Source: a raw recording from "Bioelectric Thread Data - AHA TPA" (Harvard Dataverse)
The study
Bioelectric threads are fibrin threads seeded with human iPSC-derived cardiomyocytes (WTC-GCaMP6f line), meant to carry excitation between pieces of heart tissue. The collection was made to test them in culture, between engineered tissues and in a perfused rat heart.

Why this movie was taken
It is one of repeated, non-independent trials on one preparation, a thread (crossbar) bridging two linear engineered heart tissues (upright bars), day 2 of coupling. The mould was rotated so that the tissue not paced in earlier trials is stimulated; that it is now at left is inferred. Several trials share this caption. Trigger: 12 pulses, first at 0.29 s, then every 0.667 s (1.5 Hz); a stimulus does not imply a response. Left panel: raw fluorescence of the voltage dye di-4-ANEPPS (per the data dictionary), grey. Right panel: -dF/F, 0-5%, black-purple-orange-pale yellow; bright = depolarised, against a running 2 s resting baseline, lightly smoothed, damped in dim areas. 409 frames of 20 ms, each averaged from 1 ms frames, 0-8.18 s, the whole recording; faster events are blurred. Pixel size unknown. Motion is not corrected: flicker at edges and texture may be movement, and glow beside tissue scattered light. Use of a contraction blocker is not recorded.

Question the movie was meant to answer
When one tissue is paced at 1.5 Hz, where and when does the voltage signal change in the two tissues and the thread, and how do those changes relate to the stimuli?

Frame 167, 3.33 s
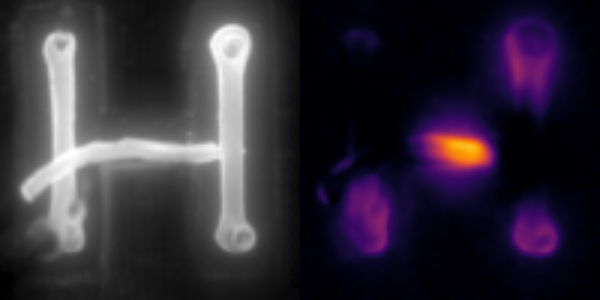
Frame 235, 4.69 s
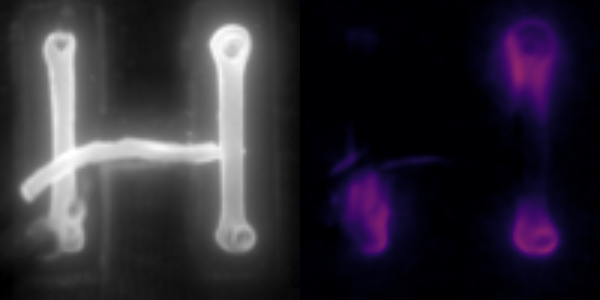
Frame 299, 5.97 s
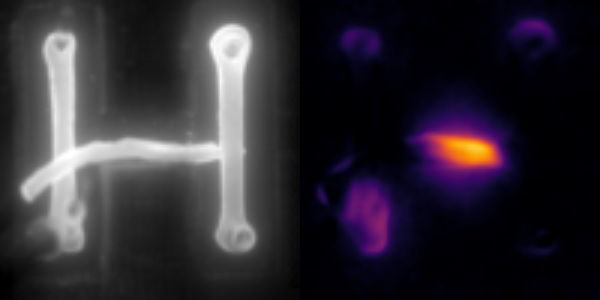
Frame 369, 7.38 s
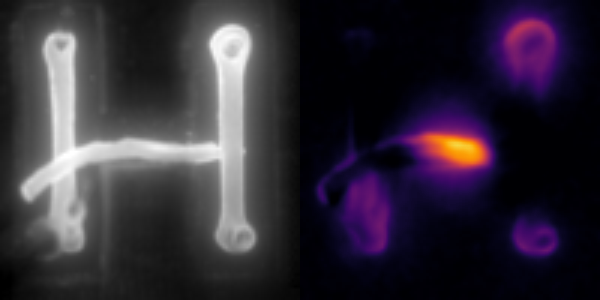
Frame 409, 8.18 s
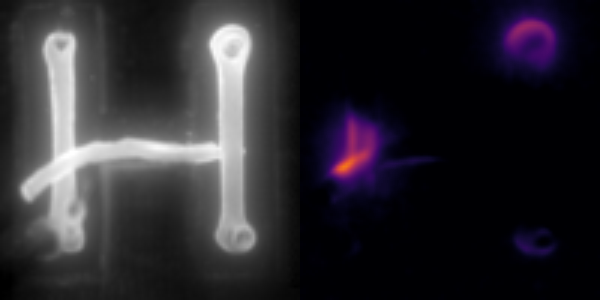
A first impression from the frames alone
Wenckebach-type block where the larger tissue drives the thin thread, while the slower thread-to-tissue contact never visibly fails. Seen: left-tissue waves pass the crossing and reach the upper end (4.43 and 7.70 s), but no bright band enters either thread arm (4.43-4.69 and 7.70-7.94 s). The kymograph shows one gap of about 1.15 s between thread waves, and no wave after about 7.4 s. Every thread wave whose arrival can be followed is answered by the right tissue, although the delay there (0.31-0.42 s in the notes) exceeds the wait at the crossing (0.10-0.26 s). Established: failure is usually expected where a small source must drive a large load. Inference: the longer delay belongs to the safer junction, so delay alone does not measure its safety. The crossing may be limited by sparse contact or by slowly recovering thread cells rather than by load.

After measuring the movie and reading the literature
Paced tissue drops beats to its thread
When one lab-grown strip of heart muscle was paced at 1.5 beats per second, the signal took longer and longer to enter the cell-covered thread bridging it to a second strip until a beat was skipped (6 of 48 beats in four recordings of one preparation), whereas all 41 thread waves that could be followed were passed on to the second strip.

Tests that would settle the mechanism could not be run: direct thread pacing, 1.5 Hz in the opposite direction, the shortest conducted interval at the right contact, 1 ms traces and histology. What follows is one preparation.

The left tissue obeys the stimulator throughout. What fails is the step from this tissue into the thread lying across it. In 056 the wait at the crossing lengthens from 127 to 184 ms over six beats. The next wave passes up the tissue at 4.08 s without exciting the thread, the wait resets to 54 ms, climbs to 220 ms in four beats, and a second beat is lost at 7.42 s. On lost beats the crossing, free end and main arm all stay silent. This is entrance block.

The sequence recurs in 057, 058 and 059: 6 of 48 beats lost in four movies. At 0.5 Hz no beat is lost, 4 of 4 in this direction and 4 of 4 in the other. At the right contact 41 of 41 followable thread waves excite the right tissue, at each of four sites measured.

The right-hand delay is 0.16-0.25 s beside the contact and up to 0.35 s deeper in the tissue, against 0.05-0.22 s at the crossing. 'Slower' therefore depends on landmarks.

Is the right contact safer? It conducts from 0.434 s after its own last beat, whereas the crossing fails at 0.447-0.515 s by its own measure. That favours the reader. Against it, the crossing filters what the right contact receives, never faster than about 0.67 s, and its delay too nearly doubles with rate. Its limit is unknown.

Recovery time alone does not set the crossing delay. At matched intervals since the last thread beat, the last conducted beat after the pause is slower than early ones by a median of 56, 29 and 27 ms in 056, 057 and 058; in 059 the comparable beat is lost. A small rise also precedes any pause in all four movies, but is under one frame. Fatigue, memory of the train and illumination are not separated.

The tissue itself shows a conduction step beside the overlap, also with the direction reversed. I infer, without test, a locally weak contact with slowly recovering thread-side cells. Size mismatch alone would predict failure in the other direction.

The nearest known case is the AV node, where an entrance step delay grows to Wenckebach block while the downstream stage is steadier (PMC10154624). I found no report of this in a thread bridge, and the record mentions only successful propagation. Averaging and baseline subtraction can shift delays by milliseconds but cannot delete whole beats. It is a clear, repeatable new case of a known kind.

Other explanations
A. Source-load mismatch alone sets the weak point (about 10%). Against: larger-to-smaller is favoured in asymmetric cell pairs (PMC12740972), yet that is the side failing (6 of 48). For some role of load: at 0.5 Hz the tissue-to-thread delay (33-36 ms) is shorter than thread-to-tissue (127 ms), over unequal paths.
B. The right contact is truly the safer junction, the reader's inference (about 40%; compatible with the best explanation). For: 0 of 41 missed; before the pause it conducts 0.434-0.453 s after its own last beat at a steady 230-245 ms, while the crossing fails at 0.447-0.515 s by its own measure. Against: those intervals use different landmarks; the crossing removes beats before they arrive, so this contact never saw thread cycles below about 0.67 s; its delay also nearly doubles with rate, 127 to about 240 ms. Its limit was never tested.
C. Pure recovery-driven Wenckebach with no slow change (about 10%). Against: checks. Memory of the pause could explain the post-pause difference but not the small rise before it.
D. Illumination or dye toxicity as contributor (about 10%). For: first drop at beat 7 (056) or 8 (057-059) of every recording. A train begun shortly before recording would do the same. Raw brightness fell only about 1% (display units). No test separates these.
E. Motion, scattered light or failed capture (under 3%). Against: thread amplitude falls about 5- to 40-fold on drops while LT stays 1:1.

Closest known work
NEAREST: PMC10154624 (passages read): rabbit heart, optical mapping with di-4-ANEPPS. A step delay between atrium and AV node grows on rapid pacing and leads to Wenckebach periods, while AVN-to-His delay stays fairly stable in the episode shown. Same: growing entrance delay with a steadier downstream stage. Differs: natural node. Left as new: the same pattern at the entrance of an engineered tissue-thread-tissue bridge, in the load-favoured direction, worsening at matched recovery interval.
PMC6610482 (passages read): atrial-like hiPSC monolayers with a narrow isthmus; delay, regional and 2:1 block at 5-7 Hz beyond the narrow-to-wide transition. Differs: fails in the small-to-large direction.
PMC12740972 (passages read): review of cell pairs; large-to-small conducts where small-to-large fails.
PMC12477673 (passages read): small EHTs implanted in rabbit heart; intermittent coupling, 2:1-4:1, modelled as field effects. Differs: graft-host.
PMC9081695 (passages read): model of Purkinje-ventricle junction; source-sink failure from fibre to muscle.
PMC6004416 (passages read): hPS-CM on fibrin microthreads, conduction velocity by calcium imaging; no coupling to tissue in the passages read.
PMC4217357 (passages read): review; expansions are prone to block.

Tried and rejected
Failed stimulus capture: rejected, LT 1:1. Late failure within the thread: rejected at 20 ms resolution, crossing and both arms silent on all 6 drops. Matched-interval result as an effect of one region or threshold: rejected over 20 site pairs and 3 thresholds, and the stimulus as reference gives the same ordering. Single recovery threshold for block: not supported, a drop at 0.515 s and conduction at 0.501-0.507 s in the same or sister movies.
WITHDRAWN: my earlier statement that the reader's 0.31-0.42 s was not reproduced; deeper RT landmarks give up to 0.35 s.
AGAINST MY READING: right-contact delay is also rate-dependent; pre-pause drift is under one frame; the residual 0.4% signal at the crossing is unexplained; 059 gives no conducted late beat for the matched comparison.
COULD PROCESSING MAKE IT? The 20 ms averaging, smoothing and running 2 s baseline blur upstrokes and could shift delays by some ms, but cannot remove a roughly 0.2 s thread action potential in both arms and the matching RT beat. No identical frames in the displayed movies. The whole recording was used, not an excerpt. Activation maps at 1.5 Hz were unreliable because beats overlap, so regional traces were used.

